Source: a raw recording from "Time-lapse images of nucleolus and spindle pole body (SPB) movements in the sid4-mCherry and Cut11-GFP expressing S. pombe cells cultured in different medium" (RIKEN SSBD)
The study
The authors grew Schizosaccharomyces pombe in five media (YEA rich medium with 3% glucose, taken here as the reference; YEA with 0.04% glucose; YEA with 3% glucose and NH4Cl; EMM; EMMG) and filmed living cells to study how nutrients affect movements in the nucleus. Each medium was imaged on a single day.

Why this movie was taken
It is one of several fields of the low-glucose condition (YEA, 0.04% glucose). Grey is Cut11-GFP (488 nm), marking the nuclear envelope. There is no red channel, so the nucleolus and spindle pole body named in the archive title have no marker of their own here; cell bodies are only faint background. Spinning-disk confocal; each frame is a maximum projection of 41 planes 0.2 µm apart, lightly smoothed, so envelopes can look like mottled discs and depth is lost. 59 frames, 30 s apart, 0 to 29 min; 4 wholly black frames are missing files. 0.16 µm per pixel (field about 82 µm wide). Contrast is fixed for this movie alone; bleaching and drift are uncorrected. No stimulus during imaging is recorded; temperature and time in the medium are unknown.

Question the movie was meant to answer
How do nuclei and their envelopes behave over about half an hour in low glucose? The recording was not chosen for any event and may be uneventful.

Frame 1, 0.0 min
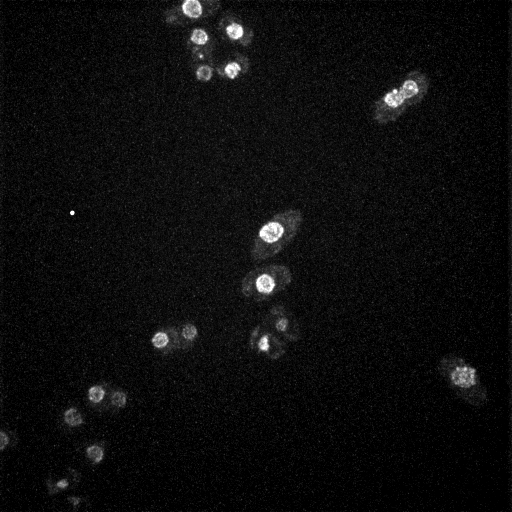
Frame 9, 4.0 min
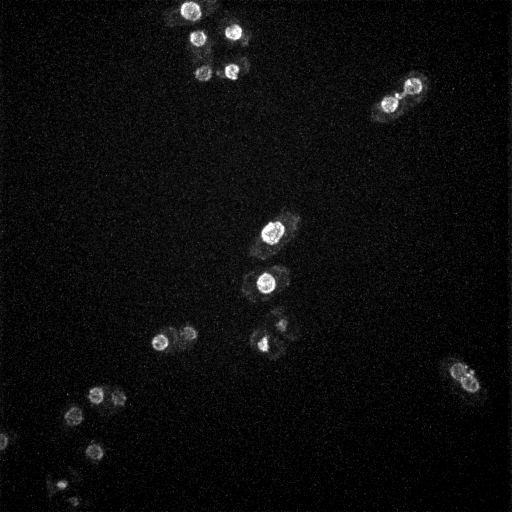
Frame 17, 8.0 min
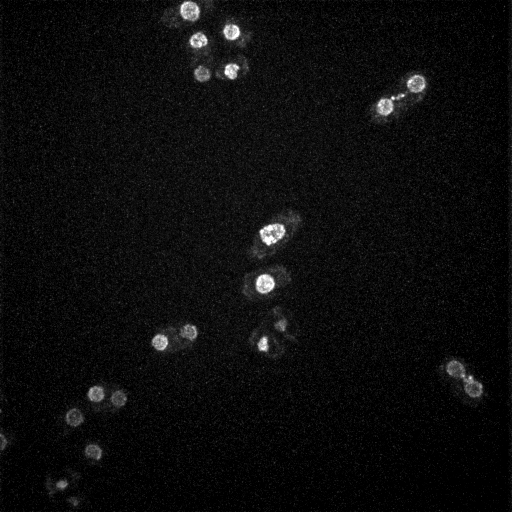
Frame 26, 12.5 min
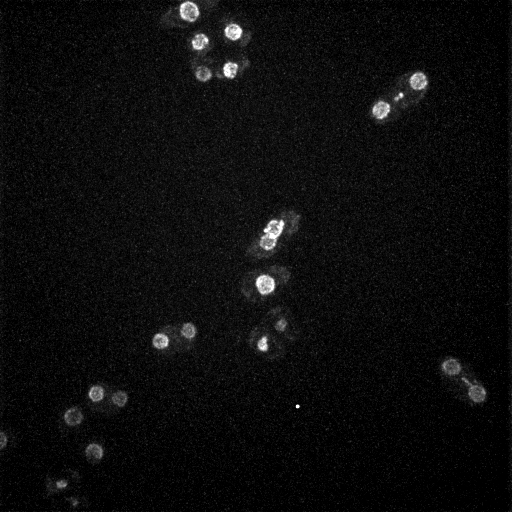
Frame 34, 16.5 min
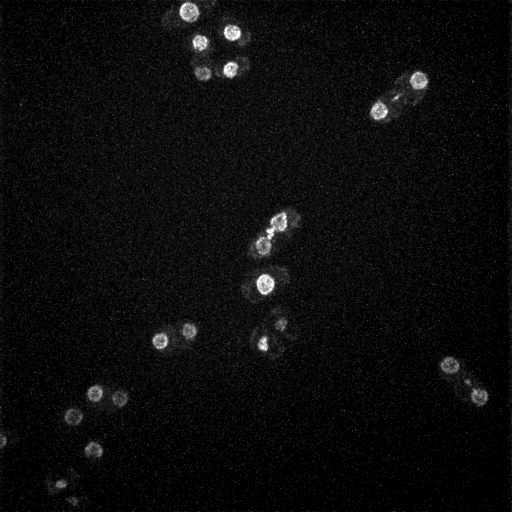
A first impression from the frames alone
A lobed, patchy nucleus divides and concentrates its surplus Cut11 clusters into the bridge. Seen: the large central nucleus is lobed, changing in outline and studded with bright Cut11 patches for about 10 min before it pinches. The patches crowd one lobe and the junction. By 16.5-20.5 min a heavy branched cluster lies between the daughters, and the formerly angular daughter is round and smoother. Known: the envelope expands in mitosis, and bridge pores can be dismantled late in anaphase. Inference: surplus or aberrant pore-rich envelope may be sorted into the bridge, the part of the envelope that neither daughter nucleus keeps. The load is clearly heavier than in the other two cells. A passive alternative is that clusters caught at the constriction simply stay there.

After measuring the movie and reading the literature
Bright nuclear-pore patches in the anaphase bridge
In all six dividing yeast cells examined, bright clumps of a nuclear-envelope protein end up where the two daughter nuclei part, in rich as well as low glucose; published work already describes much of this, and no active sorting was shown.

Sorting cannot be tested here: that needs clusters followed in 3D and a second pore or membrane marker. What follows is about position and intensity in projections.

Fission yeast divides its nucleus without dismantling the whole envelope. The nucleus becomes a dumbbell, and the bridge between daughters is cut by local breakdown. The first reader proposed that a patchy nucleus in low glucose sorts surplus Cut11-rich envelope into this bridge.

The structure is real: patches, pinching, then a branched bright bridge cluster. Foci at the junction or bridge occur in 6 of 6 dividing cells examined, four in low and two in 3% glucose. Two other low-glucose fields showed no division in sampled frames.

Before pinching the central cell's patches move towards the middle. The ratio of bright pixels to area there rises from about 1 to 1.7. The other two testable low-glucose cells reach 1.77 and 1.61. A uniform two-sphere null never exceeded 1.57 in 80 draws. In 3% glucose the ratio was 0.54 and 0.12, with patches on one lobe. This favours some crowding at the midzone in low glucose, but cells are few, rotation is possible and the null is simple.

As the central daughters part, bridge signal rises from 3.8 to 14.7 while the total stays at 71-77, and both daughters lose 12-15%. This is repartition, and it does not single out the angular daughter. That daughter rounds up but its patchiness is unchanged. Total is roughly conserved in three of five cells; in both 3% cells it rises 18-24%, so new accumulation is not excluded there. Overlapping lobes in a maximum projection can hide and then reveal signal, so these are not true sums, and early frames are partly saturated.

The bridge later fades in 4 of 4 cells followed. In the central and upper-right cells daughters gain little or nothing; an interphase neighbour of the central cell falls only about 7% over the same time. In the lower-right cell and one 3% cell daughters gain about half of what the bridge loses. Loss without return is thus 2 of 4.

The central cell's load exceeds its two neighbours' by only 1.4- to 2-fold.

The record reports nothing on this and no accompanying paper was found. Varberg et al. show clusters and excess membrane entering the bridge in nem1 mutants, propose removal there, and see Cut11 pores in bridges. What is left as new is a strain without a listed envelope mutation and the tentative media difference.

Best reading: ordinary partition of envelope patches into a bridge that is then dismantled (about 0.7). Active sorting remains possible (about 0.2); mechanism is untested.

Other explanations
1. Active sorting of surplus envelope into the bridge, about 0.2. For: midzone ratio rises to 1.61-1.77 in 3 of 3 low-glucose cells, above all 80 null draws; similar behaviour reported in nem1 mutants. Against: 0 of 2 in 3% glucose, where patches sit on one lobe yet the bridge still becomes bright; the null treats speckles as small and even, not real clusters, so it is lenient; nuclear rotation is possible; upper-daughter patchiness does not fall; nothing shows surplus.
2. Clusters formed anew in the bridge, about 0.07. For: total rises 18-24% in the 3% cells. Against: in the central cell patches are at the junction by frames 24-27 and total is flat; overlap clearing in a maximum projection can also raise the total.
3. A low-glucose-specific effect. For bridge foci it is contradicted: 3% cells have brighter bridges, though much longer. For midzone crowding before pinching, 3 of 3 against 0 of 2 is suggestive only: few cells, one imaging day per medium, shorter cells in low glucose.
4. Artefact, below 0.03 for the foci, which persist over 15 min and move with the cell. Projection could, however, produce part of the apparent crowding and of the bridge rise: lobes overlap in the middle, and a maximum projection hides overlapped signal and then reveals it. Display saturation hides early changes.
Untested background: the Cut11-GFP tag may itself promote patches.

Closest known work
Nearest: PMC8967992 (Varberg et al. 2022; opened). Same: in nem1-deletion cells, pore clusters worsen before division and are frequently enriched in the anaphase bridge with excess membrane, after which daughters look normal; the authors propose the bridge as a site of removal. They also report bridge pores with Cut11 and Nup37 but lacking Nup60, cite Zhang & Oliferenko 2014 for tts1-deletion clusters in the bridge, and mention rare ring clusters in wild type. Differs: mutants for the cluster behaviour, Nsp1-mCherry, YES medium.
Left as new: the behaviour in a tagged strain with no listed envelope mutation, and the possible difference in midzone crowding between media (3 of 3 against 0 of 2), which is unproven.
PMC11148042 (Nageshan et al. 2024; opened). Same: midregion pores are dismantled and trigger local breakdown. Differs: telomere entanglement, Nup60 marker.
PMC8129912 (Dey & Baum review; opened). Same: a subset of pores at the bridge midzone disassembles. Differs: no patch load.
Dey et al. 2020 and Exposito-Serrano et al. 2020 are the primary papers; seen only as cited in these, not opened.

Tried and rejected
- The first crop missed the target nucleus.
- The automatic daughter detector jumped to a neighbouring nucleus or swapped daughters; those central-cell series were discarded.
- One tracking run crashed. The a check version collapsed onto the bridge for the central cell, and its field10 series is weakly tracked; neither is used. The central cell was re-tracked with checked masks.
- Interphase values in checks used a wrong centre and are not used.
- A fixed-threshold bridge measure included cytoplasm; a relative threshold replaced it.
- The lower-right cell's bridge at frame 12 (0.0) is a tracking dropout, not biology.
- Small masks under-measured 3% daughters; larger ones were used in a check. Bridge fractions there remain inflated by bridge length.
- My earlier statements that loss occurs without return, and that signal is conserved, were too general; a check narrowed them to 2 of 4 and 3 of 5 cells.
- My earlier statement that crowding could simply be projection was tested with a null: not a full account in low glucose.

